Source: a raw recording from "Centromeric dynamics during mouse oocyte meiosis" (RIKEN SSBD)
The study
The collection holds confocal time-lapses of mouse oocytes in meiosis, on SUMO, PIAS ligases, Sgo2 and the phosphatase PP2A at centromeres, and on centromeric cohesion.

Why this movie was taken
It is one of several recordings of oocytes expressing PP2A-B56-mNeonGreen; the file name suggests it belongs to a supplementary figure panel, S2B. Green is the PP2A-B56 fusion (B56 is a regulatory subunit of PP2A; the isoform is not stated). Magenta is H2B-mCherry, marking chromosomes. No drug, mutation or knockdown is mentioned. One panel, a maximum projection of 10 planes 2.7 µm apart, so depth is lost and objects at different heights overlap. Field 30 µm, 0.068 µm per pixel. 234 frames about 4.3 min apart, 0 to 1002 min; time zero is the start of the recording, and the meiotic stage there is not recorded. Images are smoothed, gamma 0.8, with one fixed contrast per channel, so a weak channel may show mostly background. Bleaching is uncorrected. Four frames are missing and black. Jumps of the whole field are probably the microscope re-centring on the chromosomes. Nobody chose this recording for what it shows.

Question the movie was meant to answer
Where is PP2A-B56 relative to the chromosomes, and does its level or location change as meiosis proceeds?

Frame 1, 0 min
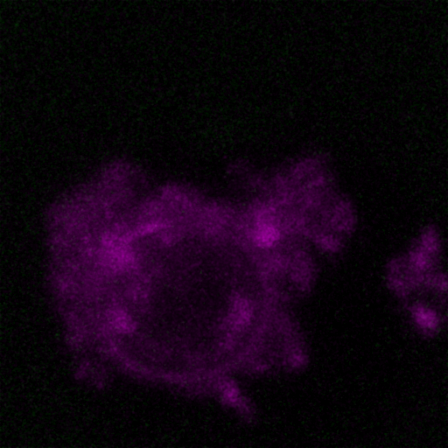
This mouse oocyte is probably still in prophase I arrest, at the germinal vesicle stage. H2B-mCherry shows soft, decondensed chromatin about 20 µm across, much of it wrapped around a dimmer round region ringed at about 12 µm, most likely the nucleolus. The compact bright patches on its rim are probably chromocenters, where pericentromeric heterochromatin clusters. A separate chromatin clump lies to one side, in the same nucleus, and no individual bivalents can be made out.

On resumption, the nuclear envelope breaks down, chromatin condenses into 20 bivalents, and a spindle aligns them. At anaphase I separase cleaves Rec8 cohesin along the arms, letting homologs part, while centromeric cohesin must survive to hold sisters together until meiosis II. In other work, Sgo2 recruits PP2A-B56 to centromeres, where it keeps Rec8 dephosphorylated and so resistant to separase; B56 also counters Aurora B/C and so helps stabilise kinetochore-microtubule attachments.

The movie asks when PP2A-B56 reaches the chromosomes and whether it stays. At present PP2A-B56-mNeonGreen is kept out of the nucleus: a disc about 24 µm wide, holding all the chromatin and the separate clump, is darker than the faintly labelled cytoplasm around it. The intact envelope therefore separates this phosphatase from the chromosomes, although a very weak centromeric pool would be missed at this contrast.

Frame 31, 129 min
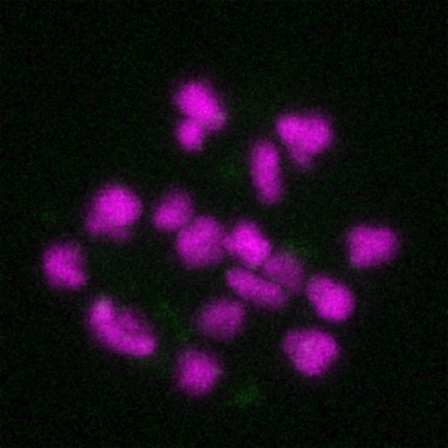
The oocyte has resumed meiosis, confirming the germinal vesicle reading, and is now probably in early prometaphase I. The envelope gave way between 26 and 30 min: PP2A-B56-mNeonGreen, excluded until then, abruptly filled the whole nuclear volume, rising three to five times above the cytoplasm by 34 min, perhaps because this region is free of organelles. It then dispersed as the chromatin collapsed into a dense mass and the nucleolar ring vanished, by 43 min. H2B-mCherry brightened as condensation packed the same histones into less volume. Compact bodies about 3 µm across emerged from the mass by 65 to 86 min, then dispersed over roughly 24 µm. About 16 can be counted; with overlap, this fits 20 bivalents. In other work, microtubules growing around the chromosomes push bivalents outward before they congress, which probably explains this spreading; no metaphase plate has formed.

PP2A-B56-mNeonGreen forms faint patches between and around the bivalents from about 80 min. They could be microtubule-organising centres or local fusion-protein accumulations, but nothing here marks either. The bivalents themselves gain almost no PP2A-B56 over their surroundings, so access to the chromosomes came first and centromeric recruitment, if any, is still too weak to call.

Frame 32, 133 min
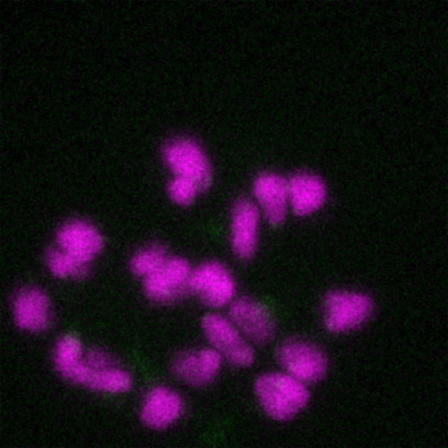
The oocyte remains in prometaphase I, and its bivalents rearrange only slightly. Nearly the whole group shifts together by almost 4 µm, patches included, so that step is probably stage or whole-oocyte movement rather than spindle-driven transport. Beyond the shift, the group turns about 5° and individual bivalents move by up to roughly 1 µm relative to their neighbours. Two overlapping bodies now separate side by side, raising the count to about 17, while two others come into contact. Microtubules probably jostle the bivalents, although tilting could produce some of this in projection. The group stays about 21 µm wide, with no congression.

The faint PP2A-B56-mNeonGreen patches keep their positions among the bivalents through the shift, so they are real, persistent structures rather than noise; their identity remains open. Pale spots recur on a few bivalents, notably at the end of an elongated one. That is compatible with a small centromeric pool, but still too weak to establish one.

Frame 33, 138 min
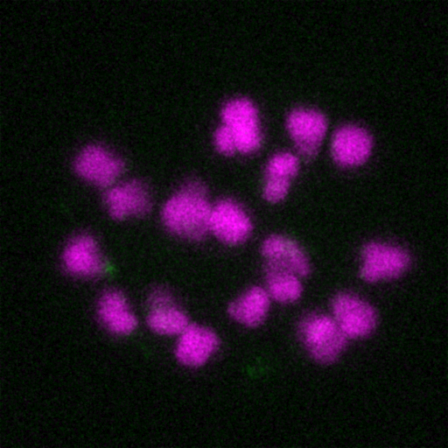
The oocyte is still in prometaphase I, with its bivalents jostled apart locally but not gathered onto a plate. The whole group jumps about 4.5 µm, again probably re-centring; beyond that, individual bivalents move 1 to 2 µm relative to one another, and the group remains about 20 µm across. An overlapping pair at the edge opens into two bodies lying end to end, and the "elongated bivalent" of the last note resolves into two with a clear gap, so it was probably two overlapping. About 18 bodies now show, closer to the expected 20. One rod-like bivalent looks shorter and two-lobed, perhaps its homologs seen as it tilts. Short-lived microtubule contacts probably drive these unequal moves, though tilting contributes in projection.

One PP2A-B56-mNeonGreen patch follows the group, while others fade or leave the imaged planes. A small focus now sits just off the chromatin, near where the pale spot lay on the supposed elongated bivalent. That spot may have been an overlying focus, weakening its centromeric reading.

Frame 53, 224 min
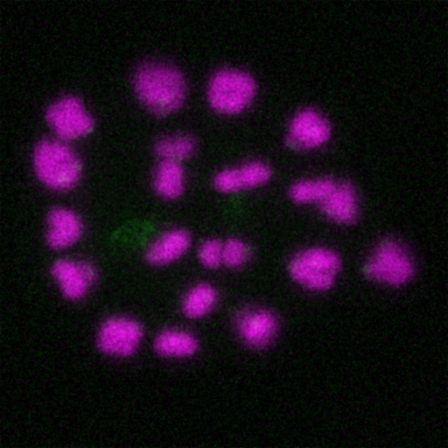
The oocyte is still in prometaphase I, its bivalents sorting into a looser, more open array without forming a plate. The overlapping central cluster comes apart, mostly by 181 min, and about 20 bodies can now be counted, matching the expected 20 bivalents if the side-by-side two-lobed body is one. The group widens by roughly 10% in projection, with rounder bivalents at the rim and slender ones inside. In other work, mouse bivalents gather into a belt around the forming spindle during prometaphase; this could be such a stage seen obliquely, but no spindle is marked. The slender, sometimes two-lobed inner bivalents are probably seen side-on, perhaps under tension; shape alone does not establish biorientation.

PP2A-B56-mNeonGreen still forms shifting patches, now inside the array, one about 3 µm across. Central microtubule-organising centres would fit, but remain unmarked. PP2A-B56 has meanwhile begun to gather on the bivalents. From about 155 to 190 min sharp points, some paired, appear on rim bivalents, 18 to 24 on chromatin where chance would give one or two; some belong to overlying patches. PP2A-B56 relative to H2B rises by roughly half to twofold while the surrounding cytoplasm stays level, so this is probably the start of centromeric recruitment, although no centromere marker is present.

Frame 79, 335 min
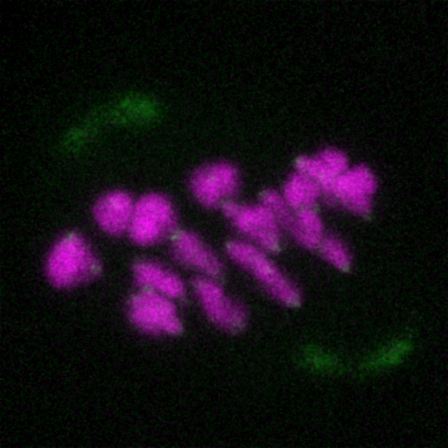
The oocyte has organised a bipolar meiosis I spindle and is now in late prometaphase I, its bivalents gathering toward a metaphase plate. The PP2A-B56-mNeonGreen patches leave the array, appear on opposite sides by about 280 to 297 min, and by 318 min form two curved caps, now about 23 µm apart. This strongly supports the microtubule-organising-centre reading, with the caps marking spindle poles. In other work, mouse oocytes fragment such centres and regroup them into two poles (PMC4501430), and KIF11 slides microtubules to elongate a spherical spindle and stretch homolog pairs (PMC12457643). A spindle turning into side view could contribute to the apparent separation.

Between the caps, the ring closes into a loose, oblique band. Inner bivalents lengthen, some from about 4 to 5–6 µm, and lie parallel to the pole-to-pole axis, as expected if homologs are pulled oppositely while arm cohesion holds.

PP2A-B56 spots multiply on the bivalents by 258 to 284 min, before the spindle is seen side-on, and now sit repeatedly on pole-facing tips, where telocentric mouse chromosomes carry centromeres. PP2A-B56 relative to H2B about doubles over this interval while the cytoplasm around stays level or falls slightly. Recruitment to centromeres is therefore likely, as reported for Sgo2 and PP2A between early and late prometaphase I (PMC12436617).

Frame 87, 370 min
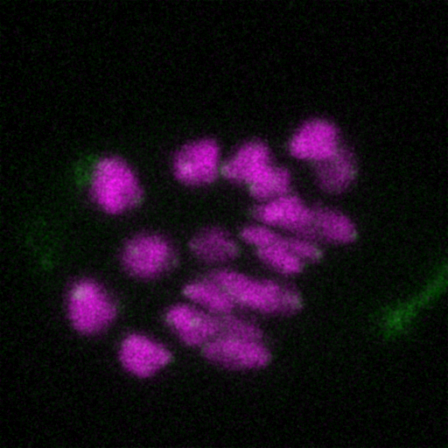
The meiosis I spindle has turned as a unit while its bivalents remain short of a metaphase plate, so the oocyte is still in prometaphase I. The line between the PP2A-B56-mNeonGreen caps swings progressively by roughly 25–30°, and the slender bivalents swing with it. This shared rotation supports the caps as spindle poles linked to the bivalents by microtubules, though whole-oocyte rolling would look the same.

One cap fades and comes to overlap a bivalent in projection, while the array reopens into a wide arc around an empty centre. The spindle has therefore probably also tilted in depth, and the gathered band in the last note was partly viewing angle. Tilt should foreshorten parallel bivalents similarly, so the round ones nearer the fading pole are probably less stretched or differently oriented.

PP2A-B56 spots persist on bivalent tips, including opposite ends of a dim central bivalent, as expected for paired homologous centromeres. PP2A-B56 on the chromosomes continues to climb, by about a third relative to H2B in 35 min, partly as a fainter signal along whole bivalents. The centromeric pool is thus still loading, and some phosphatase may bind chromatin more widely.

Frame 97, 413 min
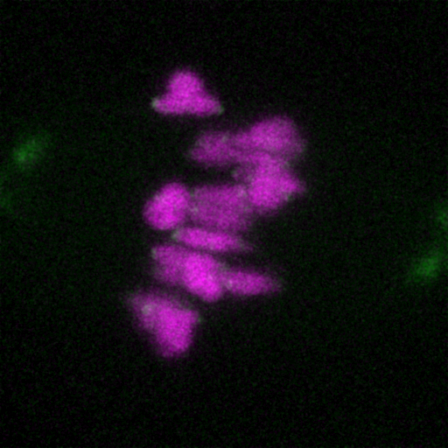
The meiosis I spindle is bringing its pole-proximal bivalents in toward the equator, so the oocyte is moving from prometaphase toward metaphase. The array narrows along the pole-to-pole axis from about 19 to 12 µm but stays about 19 µm across it. The gap to the nearer pole opens mainly between 383 and 391 min, then the round bivalents close up with the slender ones until the band is loose and staggered. Kinetochore motors and chromokinesins probably drive this congression.

The PP2A-B56-mNeonGreen caps now lie about 28 µm apart, up from 23–24. Spindle elongation or loss of tilt could explain that, but untilting alone should also lengthen the slender bivalents, and they show no clear gain.

One outlying bivalent has become triangular, with PP2A-B56 spots at two corners facing opposite poles. It is probably bioriented, its centromeres pulled apart while its arms bulge outward. PP2A-B56 on the bivalents rises again, by about half relative to H2B since 370 min, with no rise in the cytoplasm. Overlap in the tighter band adds to raw brightness but should affect H2B too, so loading probably continues as anaphase approaches, when Rec8 at centromeres will need protection.

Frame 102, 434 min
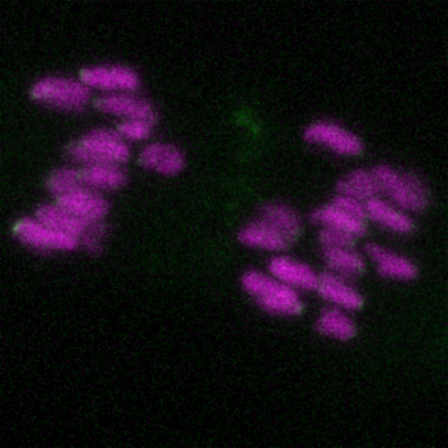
The oocyte has entered anaphase I: its homologs part and move poleward as two chromosome groups. Bivalents still hold together in a staggered array at 426 min. By 430 min the array stretches, and near the former triangular bivalent a chain of short rods extends along the spindle axis. At 434 min a gap separates the groups, whose centres lie about 17 µm apart. Bodies of 5–6 µm have given way to rods about 3–4 µm long, as expected for dyads. APC/C activation and separase cleavage of arm Rec8 probably triggered this within one or two frames, about 6.7 h after envelope breakdown, and without a tight plate ever appearing. A few dyads trail, leaving one group particularly staggered.

PP2A-B56-mNeonGreen spots remain on several outward, leading tips in both groups. This strengthens the centromeric reading and fits protection of the cohesin joining sisters, though cohesin is not imaged. The chromosomal level, steady from about 408 to 426 min, now drops by about a third relative to H2B in two frames. In other work, most Sgo2 leaves pericentromeric chromatin at meiosis I exit (PMC12436617), which could release PP2A-B56; looser packing may add to the fall. A faint PP2A-B56 patch between the groups remains unidentified; the pole caps are probably now outside the field.

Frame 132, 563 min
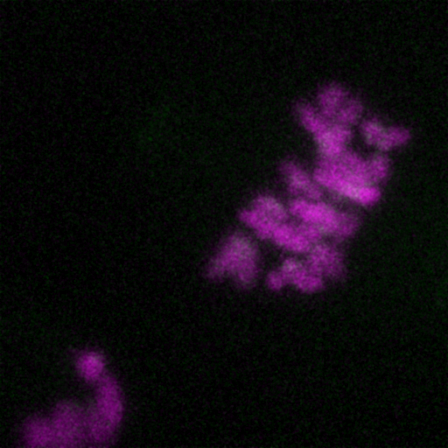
The oocyte has completed meiosis I segregation and entered meiosis II without rebuilding a nucleus. PP2A-B56-mNeonGreen moves to the central spindle: from 439 to 447 min dozens of bright foci form a layer between the parting sets, then gather into a fibrous, bright-rimmed body about 7 µm wide at 456 min and 6 µm by 469 min. It far outshines any centromeric signal and saturates the display. It lies between the two sets, as expected for a central spindle condensing into a midbody; a sister oocyte shows the same body edge-on as a thin disc. In other cells a KIF4A–PP2A-B56 complex regulates the anaphase central spindle (PMC7108865). The body dims from about 505 min, then leaves the field at 542–546 min, so its fate is unknown.

One set scatters around this body at 507–529 min, then gathers by 538 min into a band now about 15 by 7 µm: prometaphase II dyads congressing to a plate. The dimmer, curved set is probably in the first polar body; no membrane is marked.

The dyads have become lobed and X-shaped, as expected when centromeric cohesin alone joins sisters. Their PP2A-B56 fell to roughly half its metaphase I level relative to H2B by 439–443 min, and is now back near that level, so the phosphatase is returning.

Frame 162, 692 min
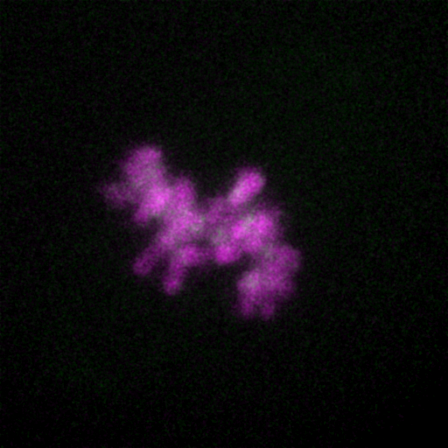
The oocyte now holds a metaphase II plate, probably in its natural arrest: over 129 min the set stays one band about 15 by 7 µm, and no sisters part. In other work, Emi2 restrains APC/C at this stage; in frog eggs, PP2A-B56 stabilises Emi2.

PP2A-B56-mNeonGreen builds up on the chromosomes. Relative to H2B it about doubles, to roughly twice its metaphase I peak, while the cytoplasm stays level, so this is recruitment rather than simply more fusion protein. The signal covers whole dyads, with brighter patches near the midline where joined centromeres should lie. In other work, Sgo2 returns to pericentromeres at high levels as oocytes reach metaphase II (PMC12436617); that could explain the patches, while the chromatin-wide part suggests another or less specific binding site.

Two very faint PP2A-B56 hazes flank the band about 23–27 µm apart, their line roughly perpendicular to it, so they are probably the meiosis II spindle poles. They and the band turn together by about 90° after 585 min, over half of it by 606 min, as a spindle or whole oocyte would. The presumed polar-body set leaves view. By 671 min many chromosomes lie parallel to the pole axis, as expected for bioriented dyads; by 692 min the band looks more ragged, perhaps from tilt.

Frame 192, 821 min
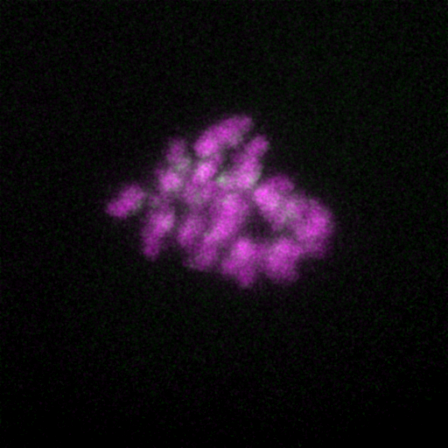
The oocyte probably remains arrested in metaphase II, and its plate is now seen obliquely. The set first tightens into a compact band about 14 by 6 µm by 735 min, with chromosomes side by side along the pole axis. It stays a band through 778 min, then opens within about 20 min into an array roughly 15 by 11 µm, with a chromatin-free gap near one side. Spindle or whole-oocyte tilt fits best, since a plate turned toward the viewer can show a central opening and separated dyads. Real loss of alignment could contribute, especially for the outlying rod. No two groups move apart, and the roughly 16–20 bodies fit 20 dyads better than 40 free chromatids, so this is not anaphase II.

PP2A-B56-mNeonGreen on the chromosomes rises further but ever more slowly, by about a fifth relative to H2B, and is close to a plateau. With less overlap, brighter spots resolve at some rod ends and between paired lobes, where joined centromeres should lie, on top of a weaker signal along the whole dyads. This supports a centromeric pool at metaphase II alongside wider chromatin binding; the new clarity of individual spots owes something to the view.

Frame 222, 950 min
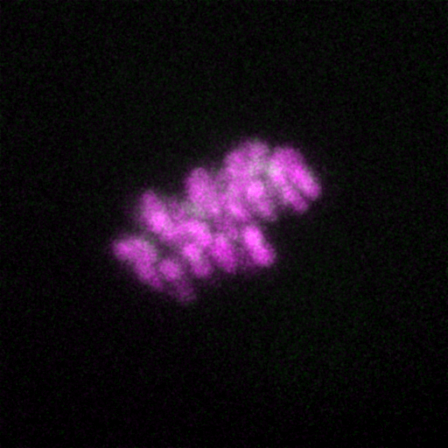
The oocyte is probably still arrested in metaphase II, its dyads again forming a plate seen close to edge-on. The set reopens into a broad array at 864 to 886 min and shows two rows at 907 min, which could suggest sisters parting. The rows then close up, leaving one band about 15 by 8 µm at 950 min with most rods parallel across it. A ring-like plate tilted in depth could show its near and far rims as two rows, so this strengthens the tilt reading at 821 min, though some real realignment may contribute. The plate also turns by tens of degrees, mostly from 886 to 929 min, then partly back, as a rotating spindle or whole oocyte would.

A PP2A-B56-mNeonGreen focus outshines the others at the plate's edge from 843 to 886 min and again, perhaps the same one, at 929 min beside chromatin. It may be a centromere or a non-chromosomal accumulation, and is not distinct now. Across the dyads PP2A-B56 has reached a plateau: it holds at a steady ratio to H2B, both signals brightening together, so the meiosis II loading appears complete and is maintained during arrest. A barely visible haze off one face could be a spindle pole.

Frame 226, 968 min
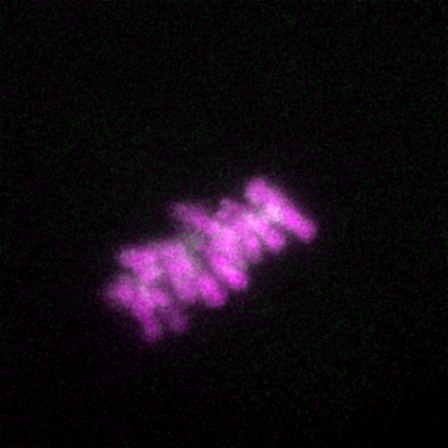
The oocyte is probably still holding metaphase II arrest, and its plate now comes almost edge-on. At 955 min the dyads still look like two loose rows with a gap, but by 963 min the rows close up, and by 968 min the band has narrowed from about 8 to 6–7 µm while staying about 15 µm long. A ring-like plate turning in depth explains this best and again argues against sisters parting, though some true tightening by chromosome alignment cannot be excluded.

Dyads now lie side by side across the plate. The clearest, at one end, is a straight rod about 5 µm long with a pale PP2A-B56-mNeonGreen patch near its middle. Sister arms splayed toward opposite poles from joined, PP2A-B56-bearing centromeres would look like this, although two overlapping dyads could too. Another faint patch travels with the plate but sits in a chromatin-poor gap, so it may not be centromeric. Neither brightens steadily, and the plate as a whole keeps its level, as expected once PP2A-B56 loading has levelled off.

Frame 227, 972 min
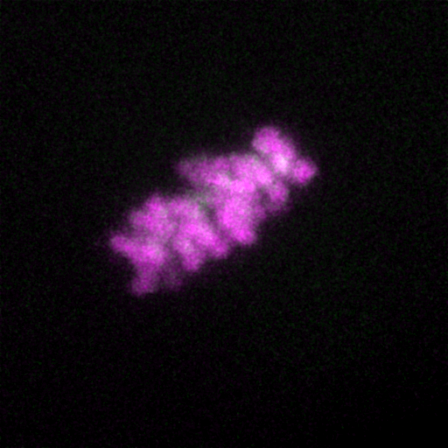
The oocyte still holds metaphase II arrest, with its dyads rearranging slightly within an intact plate. The whole plate moves about 3 µm in one step, probably re-centring or whole-oocyte drift, but stays a nearly edge-on band about 15 by 6–7 µm.

The clearest local change is at the plate's end, where the straight 5 µm rod of the last note now appears as a thicker body and a small round one with a dim gap between. It may have been two overlapping chromosomes, so it is weaker evidence for a single bioriented dyad than I suggested. A dyad bending or tilting at its joined centromeres would also fit, since the pale PP2A-B56-mNeonGreen patch lies at the thicker body's end, beside the gap. One such split, with no poleward movement of the set, does not indicate anaphase II.

The faint PP2A-B56 patch in the chromatin-poor gap moves with the plate again, so it is a persistent structure, though still not assignable to a centromere. Neither patch clearly brightens.

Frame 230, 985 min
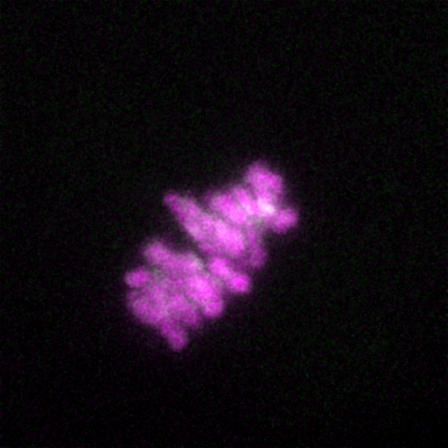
The oocyte still holds metaphase II arrest while its plate turns by roughly 10° and tilts slightly, now about 13–14 by 8 µm. By 976 min a cleft crosses the plate and persists, splitting it into two clusters. The cleft runs parallel to the dyads and probable pole axis, whereas sister separation would open a gap along the plate's length. It therefore probably reflects uneven dyad spacing exposed by tilt or microtubule-driven shuffling, not anaphase II. Dyads beside it stand out as rods across the plate, although the longest, about 6 µm, may be two overlapping.

The end body forms a nearly straight 5 µm rod again at 980 min, then bends at the PP2A-B56-mNeonGreen patch by 985 min. This revives the reading of one dyad flexing at joined centromeres, though touching neighbours remain possible. The patch fluctuates without trend, which fits retention. The other PP2A-B56 patch, probably the same one, borders the cleft beside a chromosome, making a centromeric position more plausible.

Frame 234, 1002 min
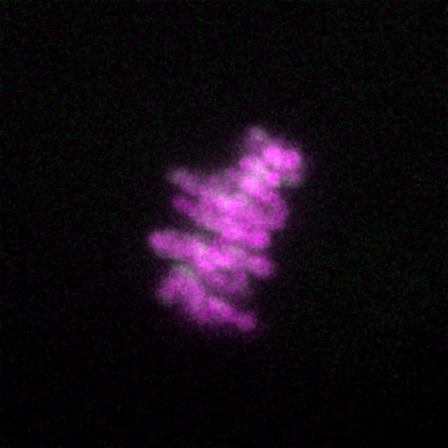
The oocyte is still in probable metaphase II arrest when the recording ends, with its dyads turning as one plate and no sister groups moving poleward. The plate rotates by roughly 20°, mainly after 989 min, and its rods turn in the same direction, as they would on a rotating spindle or in a rolling oocyte. It remains about 13 by 8 µm. The cleft narrows by 1002 min as chromosomes close up across it, supporting uneven spacing or tilt. One apparent 8 µm rod is too long for a single dyad, so neighbours probably overlap end to end.

The bright PP2A-B56-mNeonGreen patch on the end body is lost by 989 min as that end becomes a rounded cluster, and only weaker foci show there afterwards, so its centromeric identity stays unproven. PP2A-B56 still covers the dyads at its plateau, with brighter patches along the midline and others at rod tips. Overall, PP2A-B56 loaded onto chromosomes through meiosis I, fell at anaphase I, then returned in meiosis II to more than twice its metaphase I level relative to H2B; its strongest accumulation was at the presumed midbody. Such abundance during arrest need not mean protected cohesin: in other work, pericentromeric cohesin is not robustly protected in metaphase II (PMC12436617).

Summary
Meiosis must part homologs while sister chromatids stay joined. In other work, centromeric PP2A-B56 protects Rec8 cohesin from separase and helps stabilise kinetochore attachments. This oocyte began at the germinal vesicle stage, with PP2A-B56 excluded from the nucleus. The envelope broke down at 26–30 min, when PP2A-B56 flooded the nuclear volume and chromatin collapsed; about 20 bivalents dispersed by 224 min. PP2A-B56 patches separated into two caps by 318 min, probably spindle poles, while bivalents stretched between them. The array narrowed by 413 min but never formed a tight plate. At 430–434 min, about 6.7 h after breakdown, homologs moved apart as rod-like dyads, probably after separase cleaved arm cohesin. PP2A-B56 foci lined the central spindle at 439–447 min and condensed into a presumed midbody by 456 min. Without rebuilding a nucleus, the retained dyads scattered, regathered by 538 min and held a metaphase II plate that turned and tilted until 1002 min with no sisters parting, as expected for arrest before fertilisation.

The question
Both level and location change. PP2A-B56 is kept off the chromosomes until envelope breakdown and stays barely enriched there until about 150 min. Points on bivalents then multiply and by 335 min sit on pole-facing tips, staying on leading tips at anaphase, the best evidence for a centromeric position. Relative to H2B, chromosomal PP2A-B56 rises roughly sixfold between 150 min and a steady level at 408–426 min, falls to about half by 439–443 min, then climbs again from about 550 min to a plateau near 800 min, over twice the meiosis I peak. The cytoplasm shows no matching rise, bleaching would work the other way, and three other oocytes show the same rise, fall and rise. In meiosis II the signal covers whole dyads with brighter foci, so it is not purely centromeric. Off the chromosomes PP2A-B56 moves from patches to poles to midbody. Projection limits exact values, and no centromere or cohesin marker is present, so protection itself is untested.

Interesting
1. Chromosomal PP2A-B56 is reloaded after anaphase I and is highest in metaphase II (about 550–1002 min). In other work, Sgo2 and PP2A build up through prometaphase I, Sgo2 is largely lost at meiosis I exit and returns by metaphase II, yet cohesin there is not robustly protected (PMC12436617). The reloading is certain; its cause and role are open. Sgo2 may recruit the foci and RepoMan, which binds PP2A-B56 in mitotic cells (PMC4703885), the chromatin-wide part. Remove each, use B56 mutants unable to bind LxxIxE motifs, and compare mNeonGreen alone.

2. PP2A-B56 was brightest between the separated sets (439–542 min). It may oppose Aurora B/C during midbody assembly and polar-body abscission. The accumulation is certain, its midbody identity fairly so, and its function is a guess. Label tubulin and Aurora B/C, and displace B56 acutely at anaphase.

3. PP2A-B56 patches became paired caps (224–335 min), suggesting phosphatase at microtubule-organising centres during pole sorting. I am fairly confident of the poles, but not that it acts there. Co-image pericentrin or Cep192, check endogenous B56, then displace it from poles.

